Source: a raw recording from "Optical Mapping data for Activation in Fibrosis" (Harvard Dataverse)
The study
The collection holds voltage-dye recordings of paced atria from 7 animals (3 control, 4 with a history of persistent atrial fibrillation), each paced from four sites, to map electrical activation.

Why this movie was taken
It is one recording of that set, not chosen for what it shows: control animal G19008, paced from the "bottom" electrode (AV-groove side; may not match the bottom of the screen). The left atrial roof (epicardium) of an isolated, perfused goat heart is stained with di-4-ANEPPS; blebbistatin suppresses contraction. Left: raw fluorescence. Right: same field, -dF/F against the first 40 ms, black -0.4% to white 3.6%, brighter = depolarised, lightly Gaussian-smoothed. Dim areas are noisy; drift and motion are uncorrected; contrast is fixed. Field 17 x 17 mm per panel. 500 frames, 2 ms each, a 1 s excerpt (6.822-7.822 s of a 10 s recording). Pacing is a regular S1 train every 500-600 ms, then one premature S2. Stimulus instants are not given; the authors' analysis windows, from movie start, are 0-228 ms (last S1 beat) and 228-328 ms (S2 beat); listed coupling 190 ms, unverified.

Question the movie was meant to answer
When and where does the tissue depolarise around the regular and premature beats, and how does any activation cross the field and recover?

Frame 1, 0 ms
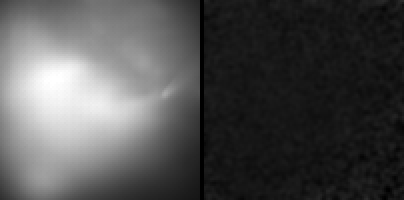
The left atrial roof is a sheet of atrial myocytes, electrically joined by gap junctions and bundled into fibres that conduct faster along their length than across it. At rest, inward-rectifier potassium current holds each cell near -80 mV. A pacing stimulus opens sodium channels in the cells at the electrode, and their current depolarises neighbours in turn, so a wave should spread through the wall. Calcium current then sustains the action potential until potassium currents repolarise the cell and its sodium channels recover. Di-4-ANEPPS in the membranes loses fluorescence in this recording band as cells depolarise, while blebbistatin uncouples excitation from contraction. The experiment asks how this control atrium conducts a regular beat, and then a premature one that arrives when recovery may be incomplete.

The myocytes are most likely in diastole now, fully repolarised and excitable, since no part of the map carries a front or a lingering plateau. That evidence is limited, because the signal is measured against these same first 40 ms and would look flat for any steady voltage; a later rise from this level would confirm rest. The uneven raw fluorescence reflects dye loading, illumination and tissue curvature rather than voltage, and the dimmest margin will give the least reliable timing.

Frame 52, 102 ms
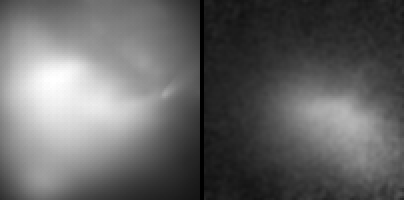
The last regular beat has reached this part of the atrial roof, and its myocytes are firing. The map stayed flat through 90 ms; the first depolarisation showed at 92-94 ms inside the right margin and grew toward the field's centre. This late rise supports the earlier reading of diastole.

The depolarised myocytes form an oblique band, roughly 8 mm long, from near the field's centre toward the dim lower-right margin, while tissue farther out is still near baseline. Sodium current there is probably passing through gap junctions to bring the surrounding cells to threshold. The elongation could reflect faster conduction along fibres, but fibre direction is not visible. The soft halo may be cells in early upstroke, or light scattered and pooled from deeper layers.

The wave's origin is unresolved. The earliest cells lie about 2-3 mm inside the right margin and several millimetres of band fired within about 2 ms, which leans toward breakthrough from deeper muscle. The margin is only about 1 ms later and noisy, so entry there remains possible. The band's sharper upper-right border could mark slower spread across it or simply the fold there.

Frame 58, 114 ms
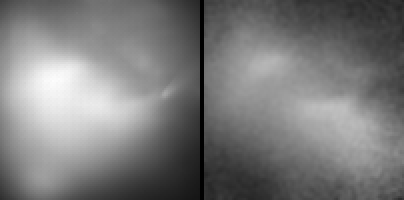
The regular beat is spreading outward through the atrial roof, chiefly toward the upper left, as each newly firing region supplies current to the resting myocytes ahead. Half-rise times put the leftward and upper-left speed at about 0.7 m/s overall, near 0.8 m/s around the centre and 0.5 m/s farther out, a plausible speed for healthy atrium.

The upper-right tissue lags: it shows only a shallow early rise, although it lies just across the band's sharp border. The lower-left corner looks dark but has already made its small rise, at about 108 ms, so its signal is weak rather than late. Conduction is therefore hindered mainly across the upper border, not on both sides of the oblique axis. The shallow early rise at upper right may be light scattered from the band or activation beneath the surface.

A second strong patch grew at upper left from about 108 ms, after the tissue between had begun to depolarise. The wave therefore probably reached it continuously, with the local peak reflecting a larger optical signal, although a deeper bundle surfacing there remains possible. The first myocytes to fire have stayed depolarised, as expected while calcium current holds off repolarisation.

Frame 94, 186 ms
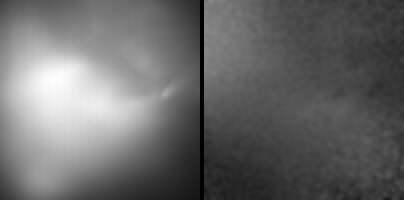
The regular beat has finished spreading, and the myocytes are now repolarising. The upper-left corner fired at about 117 ms, giving the strongest signal in the field, so the earlier upper-left patch looks like part of this advancing wave rather than a separate breakthrough.

The upper right fired at about the same time, although it lies only 7 mm from the first band. Its optical upstroke was slow and two-stepped, with half-rise about 15 ms after the band, and front speed across the sharp border fell to roughly 0.3 m/s. Poor coupling across fibres, a muscle discontinuity or a longer path over a fold could cause this; weak signal alone would lower the height, not the timing.

The upstroke took roughly 13 ms in the corner, whereas losing half the signal took some 70 ms, as expected when sodium current drives firing and potassium currents slowly outweigh waning calcium current. The gradual fall fits the triangular atrial action potential. Centre and upper left both retain nearly half their peak signal, so many cells are still incompletely recovered. The upper left lingers because it fired later: its action potentials to half recovery are shorter, about 70 ms against 79 ms in the central band. Earlier work links this inverse pattern to electrotonic current between early- and late-firing cells (PMC3792354).

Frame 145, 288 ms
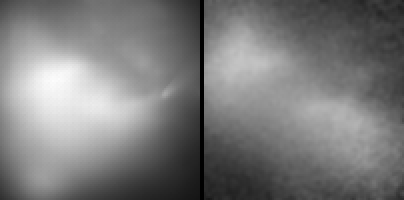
The premature beat has now captured this atrial roof and is crossing it. The myocytes first nearly finished repolarising, with about 11% of the signal left at 254 ms, so most had probably regained excitability, although some sodium channels may still have been recovering. From about 260 ms the wave reappeared in the same oblique band, and the upper-left myocytes fired at about 280 ms, with the corner still rising at 288 ms.

The route repeats, but conduction is slower. The band-to-upper-left delay grew from about 11 to 13.5 ms, so speed fell from about 0.75 to 0.63 m/s. The delay across the sharp upper-right border grew more, from about 15 to 21 ms: that tissue made a shallow step, paused for some 10 ms, and is only now rising steeply. Local speed there dropped to roughly 0.2 m/s. Incompletely recovered sodium current meeting a weakly coupled border would produce this, though the optical signal cannot name the structure. The recurring upper-left patch and weak lower-left corner suggest stable tissue or optical properties.

The two beats reached the band 169 ms apart. Because slower premature conduction would lengthen that interval, the listed 190 ms coupling looks doubtful.

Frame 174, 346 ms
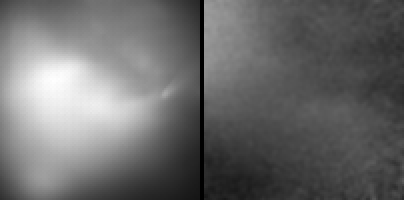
The premature beat has completed its crossing, and the atrial myocytes are repolarising without any sign of re-excitation. The upper-left corner finished its upstroke by 298-300 ms, and the upper right completed its delayed rise at the same time. The premature wave therefore invaded the same regions as the regular beat, with marked delay at the upper-right border but no persistent block.

Repolarisation is again much slower than the upstroke. The central band faded first, reaching half recovery at about 337 ms, and retains about 45% of its signal. The corner, which fired last, retains about 60% and remains the brightest, and its larger optical response exaggerates the difference. Recovery roughly follows firing order. Outward potassium currents are probably now exceeding inward calcium current.

The action potentials have shortened, as expected after a brief diastole: half recovery in the central band took about 73 ms, against 79 ms in the regular beat, and about 67 against 70 ms at upper left. Slower conduction together with a shorter action potential shortens the length of tissue a wave occupies, a change that can favour re-entry in general.

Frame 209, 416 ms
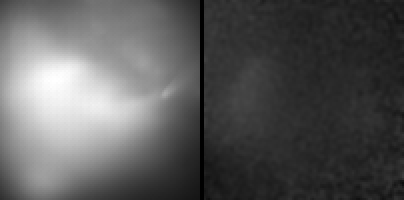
The myocytes have nearly completed repolarisation after the premature beat, and a small group may now be depolarising again. At 380 ms the central band still held about a fifth of its signal and the upper-left corner more than a quarter; by 410 ms both were down to about 13-15%. The wave's tail thus kept the firing order. Four-fifths recovery took about 120 ms in the central band and 108 ms at upper left, only 3-6 ms less than after the regular beat, so shortening is small at this level.

From 414 ms a faint, elongated patch several millimetres long has risen left of centre, where 404 ms showed almost none. Its coherence sets it apart from pixel noise, and it lies off the oblique band where both earlier waves first appeared. It could be the early upstroke of an unscheduled beat, about 155 ms after the premature wave entered the field and some 145 ms after these same cells last fired, arriving by re-entry, from an ectopic site or through deeper muscle. A motion artefact remains possible; growth and spread would establish a true wave.

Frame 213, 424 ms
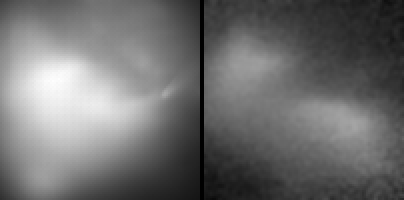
An extra beat is now depolarising much of this atrial roof, so last note's motion artefact is unlikely: the left-of-centre patch strengthened and spread within 8 ms, as an action-potential upstroke would, with no matching shift in the raw image.

These myocytes fire in a different order from the paced beats. Left-of-centre tissue led, and by 418 ms a second patch was rising about 9 mm away, toward the lower-right margin, while the tissue between was still near baseline. The two regions' upstrokes are only 1-2 ms apart, so surface conduction between them would need several metres per second, far above the 0.6-0.8 m/s of the paced beats along this route. Excitation therefore probably reached the two regions separately, through deeper bundles or around the field's edge. By 422-424 ms depolarisation bridged them, whereas the upper right has yet to fire.

Re-entry triggered by the premature beat, an ectopic focus or an unlisted stimulus could each be the source. Recovery was evidently sufficient for the tissue to fire again.

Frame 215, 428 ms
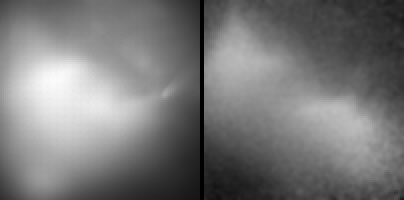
The extra beat is recruiting more of the roof: its two early regions have merged into one depolarised oblique band, and myocytes beyond the upper-left region are now firing. The tip there advanced about 2 mm toward the top edge in 4 ms, roughly 0.5 m/s. That is similar to the paced beats, so sodium current seems to have recovered enough for near-normal conduction, although the short interval and blurred edge make this approximate.

The tissue between the two regions rose together, without a clear front sweeping from one to the other. This fits two fronts meeting and ending where each finds refractory cells, but scattered light or activation from deeper layers could also fill the gap.

The upper-right tissue has barely risen. Because it also fired late and modestly in the paced beats, delay or weak signal is likelier than new block. The lower-left corner remains uninformative. Nothing here yet separates re-entry, an ectopic focus and an unlisted stimulus.

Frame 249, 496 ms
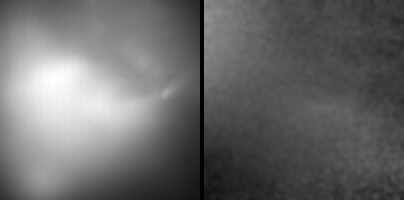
The extra beat has now crossed the whole visible roof, and its myocytes are about half repolarised. The upper-left corner fired at about 429 ms and the upper right at about 430 ms, only some 9 ms after the band, against 15 ms for the regular and 21 ms for the premature beat. This supports late activation there rather than block, and it shows that the delay depends on how the wave arrives, not only on prematurity.

Repolarisation then took over as potassium currents outweighed waning calcium current. The central band and the left-of-centre tissue, which fired first, have lost slightly over half of their signal, while the upper-left and upper-right tissue, among the last to fire, keep about 55%. Half recovery in the central band took about 67 ms, against 73 ms after the premature beat, but at upper left it took about 72 ms against 67 ms. A uniform shortening after another brief diastole does not explain that. Because the two regions now fired almost together, electrotonic current between them would no longer lengthen the early band and shorten the late corner, which probably contributes.

No new front has appeared by 496 ms, but that does not exclude a circuit, because the previous interval was about 145-155 ms.

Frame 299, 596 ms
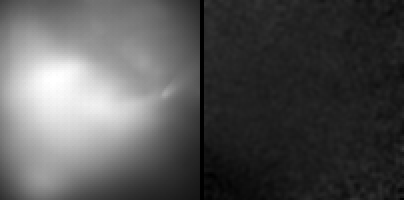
The atrial roof has finished recovering from the extra beat and is now electrically quiet. Most residual signal drained away by about 546 ms, with the upper left and upper right last, and the map then settled to within 10% of the peak above its starting level. This slow tail fits late repolarisation as potassium currents, increasingly the inward rectifier, return the myocytes to rest, though drift could add to it. The return to baseline also argues against large lasting drift.

Four-fifths recovery took about 111 ms in the central band, some 8 ms less than after the premature beat, but about 116 ms at upper left, some 8 ms more. The shortening is therefore confined to the band, which fits a change in firing order better than a general fall in action-potential duration.

No front has appeared in the 180 ms since the extra beat began. A circuit repeating at the earlier interval of about 145-155 ms should have re-entered by about 575 ms, when the tissue was largely repolarised. Sustained re-entry at that rate through this region is therefore unlikely. A single re-entrant turn, one ectopic discharge or an unlisted stimulus all remain possible.

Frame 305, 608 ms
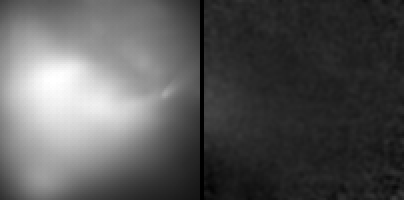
The quiet roof is probably being excited again: myocytes along its left margin appear to be starting a new upstroke. The map stayed at baseline through 604 ms, showed only a trace at that margin at 606 ms, and by 608 ms had a coherent patch about 5 mm tall reaching 3-4 mm into the field. The patch is still faint, so motion is possible, but its rapid growth without an obvious raw-image shift favours depolarisation.

Both paced beats first appeared in the oblique central band, so a stimulus from the same electrode is an unlikely cause. The extra beat began left of centre, and this one seems to enter from beyond the left margin, about 190 ms later. That longer interval and different entry could mean a slower or shifting re-entrant path, or another ectopic discharge. A single re-entrant turn or ectopic discharge would no longer explain all the unscheduled activity if this wave spreads. The longer rest should also have left more sodium channels available.

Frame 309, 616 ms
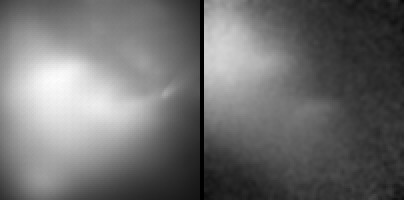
A second extra beat is now established: the faint depolarisation at the left margin has grown into a propagating wave, so motion is no longer a likely explanation. Myocytes just inside that margin fired first, at about 611 ms. The upper-left corner fired at about 614 ms, while a weaker edge ran along the oblique band toward the lower right, roughly opposite to the paced beats.

The front is moving at an apparent 1.1-1.6 m/s, roughly two to three times the regular beat's speed in the same tissue. The upper-left upstroke is also quicker, about 8 ms against 13-14 ms. In other hearts, optical upstrokes sharpen when conduction is faster (PMC6798176), so the change is probably not just a blurred edge. Sodium-channel recovery is a poor explanation, because the better-rested regular beat was slower. A wave reaching the surface nearly at once from deeper muscle, or one running closer to fibre direction, is likelier.

The lower-left corner made only its usual small rise, but on time, at about 612 ms, which supports weak signal there. The upper right remains near baseline.

One isolated ectopic discharge or re-entrant turn cannot explain both extra beats. Shifting re-entry, repeated ectopy or unlisted stimulation remain possible.

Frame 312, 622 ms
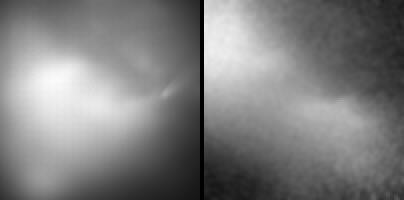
The second extra beat has now swept along the oblique band toward the lower-right margin, recruiting myocytes in nearly the reverse of the paced order: the upper-left corner, last to fire in the earlier beats, was among the first, and the lower right and upper right are last. Upstrokes passed from the left margin to the band, about 10 mm, in some 7 ms, an apparent 1.4 m/s, against roughly 0.6-0.75 m/s for the paced beats over the same path. The fast front therefore persists across the field. Conduction along this route is not the same in both directions, unless part of the speed comes from deeper muscle firing ahead of the surface.

The band's upper-right border stays visible because the tissue beyond gives about half the signal, but the delay there has nearly gone. The upper right is halfway through a single smooth upstroke only about 4 ms after the neighbouring band, against 15 ms in the regular and 21 ms in the premature beat. That lag thus depends strongly on arrival direction: it is long when a wave must cross the border from the band and short when the wave runs alongside it from the left. This favours weak coupling across the border, or a longer path over a fold, over weak signal alone.

The reversal makes a repeat of the original pacing-site activation unlikely, but the source remains outside view.

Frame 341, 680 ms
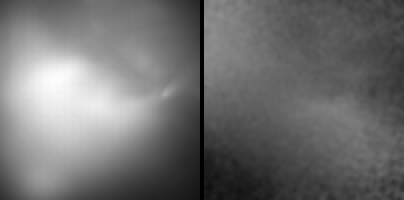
The second extra beat has finished crossing the roof, and its myocytes are now repolarising. Lower-right tissue was still depolarising after 622 ms and peaked near 630 ms. The upper right peaked near 638 ms, so it was the last tissue to complete activation rather than being blocked.

The signal has since drained over about 50 ms, as expected when potassium currents outweigh waning calcium current. The upper-left myocytes, early to fire this time, are close to half recovery, the central-to-lower-right band is a few milliseconds behind, and the upper right still holds about two-thirds of its signal. After the paced beats the upper left recovered last or nearly so. This shift with reversed propagation supports recovery following firing order, rather than a fixed regional difference in action-potential duration. Half recovery took about 70-72 ms in both the upper left and the band, so the gradient seen in the paced beats has nearly vanished.

All these regions remain well above baseline, so recovery is incomplete. No new front is visible, but only about 70 ms have passed since this beat appeared, too soon to judge whether the activity has ended.

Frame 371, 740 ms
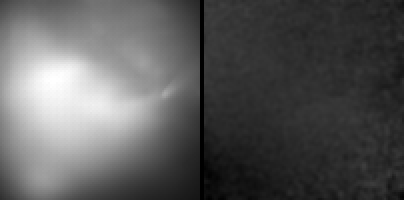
The atrial myocytes are in late repolarisation after the second extra beat, with roughly 16-18% of the signal left in the upper left and central band, so most have probably regained excitability. The signal drained quickest up to about 710 ms, then tailed off. The slow tail fits late repolarisation, with inward-rectifier current returning cells to rest, although drift could contribute.

Upper-left tissue and the central band faded nearly in parallel, reaching four-fifths recovery at about 731-735 ms, while the upper right, last to fire, needed until about 750 ms elsewhere in its slower tail and still holds over a fifth of its signal. This again supports recovery following firing order. In the central band half recovery took about 72 ms, some 5 ms longer than after the first extra beat, while the upper left changed little. A longer rest before this beat, about 195 ms between firings there against about 155 ms, would lengthen the action potential in that way, although the changed firing order may also contribute.

No new front has entered, but this does not show the activity has ended: the last interval was about 190 ms, so a repeat would be due near 800 ms, and it would now meet largely recovered tissue.

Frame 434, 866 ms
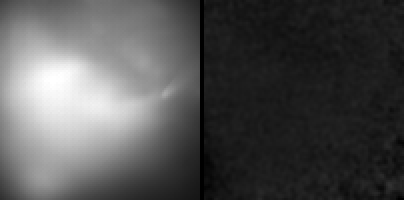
The atrial roof has returned to electrical rest, and the activity after the premature beat appears to have stopped, at least in this region. The residue at 740 ms drained slowly to near the starting level by about 800 ms, as the myocytes made their final return to rest, although drift could account for part of this tail.

No wave arrived near 800 ms, when a repeat of the 190 ms interval was due. A beat is unlikely to have been missed, because each earlier one left signal for over 100 ms. The roof has now been silent for about 260 ms since the second extra beat, and the tissue should be excitable, so the quiet more likely reflects absence of an arriving wave than local refractoriness.

A short-lived re-entrant circuit that broke, ectopy that ceased, or unlisted stimuli that ended would all fit. Sustained re-entry through this region at the earlier rates does not, though activity elsewhere remains unseen.

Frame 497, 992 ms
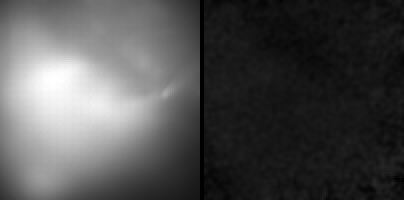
The atrial myocytes stay at rest to the end of the excerpt, presumably held near their resting potential by inward-rectifier current. The roof has now been silent for about 385 ms since the second extra beat, roughly twice the longest interval between the unscheduled waves. This strengthens the case that the activity stopped, at least here, although an undetected circuit elsewhere or a later beat cannot be excluded.

The map has darkened slightly, most clearly in the upper middle near the sharp tissue border. The change is slow and spreads no front, so small residual motion or drift is likelier than hyperpolarisation. Dye bleaching would push this inverted signal the other way.

Taken together, this control atrium conducted a premature beat along the regular route, more slowly and with a longer delay across the upper-right border but without lasting block. It then fired twice more from different directions before falling quiet. Slowed conduction and a shortened action potential make brief, shifting re-entry plausible, but ectopy or unlisted stimuli remain possible because the sources were never in view.

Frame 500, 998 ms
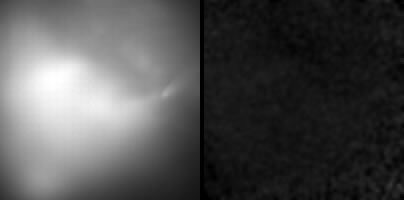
The atrial myocytes remain at rest in these last 6 ms, and no new beat begins before the excerpt ends. A starting wave should raise a coherent patch that grows from frame to frame, as both extra beats did within 2-8 ms of their first trace. Here the map only becomes grainier, mostly along the dim right and lower-right margin, with specks that change place between frames. That pattern fits noise where fluorescence is weak, perhaps less smoothed at the end of the recording, rather than myocytes depolarising.

The quiet since the second extra beat appeared now stands at about 390 ms. The roof is probably excitable, with potassium current holding the cells near rest and most sodium channels available, but no stimulus tests this. The source of the extra beats therefore stays unresolved, and a wave arriving just after the excerpt cannot be ruled out.

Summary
The atrial roof is a sheet of myocytes coupled by gap junctions: sodium current drives each upstroke, local current excites the next cells, and potassium currents gradually overcome calcium current to restore rest. The last regular beat appeared at 92-94 ms in an oblique band from the lower right toward the centre, spread to the upper left at about 0.7 m/s, finished by about 126 ms and had lost almost 90% of its signal by 254 ms. The premature beat followed the same route from about 260 ms, roughly 10-20% slower, crossed by 300 ms and had largely recovered by 410 ms. The tissue then fired twice more. At 414 ms a beat began left of centre, with a second early region toward the lower right; they merged by 428 ms. At 606 ms another entered at the left margin and ran along the band in reverse at an apparent 1.1-1.6 m/s, reaching the upper right last. Recovery was nearly complete by 800 ms, and no further beat appeared.

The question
Largely answered. Frames at 92-126 ms show the regular beat, and those at 260-300 ms the premature one. Both crossed from the lower-right-to-central band to the upper left. Both were delayed across a sharp border to the upper right, by about 15 ms in the regular beat and 21 ms in the premature one, without lasting block. The decline at 126-254 ms and 300-410 ms shows recovery roughly in firing order; half recovery in the band took about 79 ms, then 73 ms. The beats reached the band 169 ms apart, which casts doubt on the listed 190 ms coupling. Earliest firing 2-3 mm inside the right margin leans toward deep breakthrough, but entry at the margin is not excluded. The lower-left corner gives little signal, and stimulus-to-activation delay cannot be measured.

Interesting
Two unscheduled beats followed the premature one (414-446 and 606-638 ms), in different firing orders. Brief, shifting re-entry in a control atrium could explain them, as could ectopy or unlisted stimuli. I am confident they are real beats, unsure of their source. Of two other control recordings in the set, one (G19009) also fired once more from a different direction, about 210 ms after its premature beat, and the other (G19011) did not. The full recordings, stimulus logs and simultaneous endocardial mapping could separate these causes.

Around 418 ms, two regions about 9 mm apart fired within 1-2 ms of each other, with tissue between them still near baseline. Deeper bundles, or a wave travelling around the field, may have fed both. I am moderately confident of separate arrival. Transmural electrodes or dual-surface mapping would test this.

The delay across the upper-right border depended on direction and prematurity: about 15 ms (regular), 21 ms (premature), 9 ms (first extra beat) and 4 ms (second, running alongside it). Weak coupling across a fibre boundary would do this; a fold that lengthens the path could contribute. I am confident of the delay, unsure of the structure. Pacing across and along the border, then fibre and connexin histology, could distinguish them.

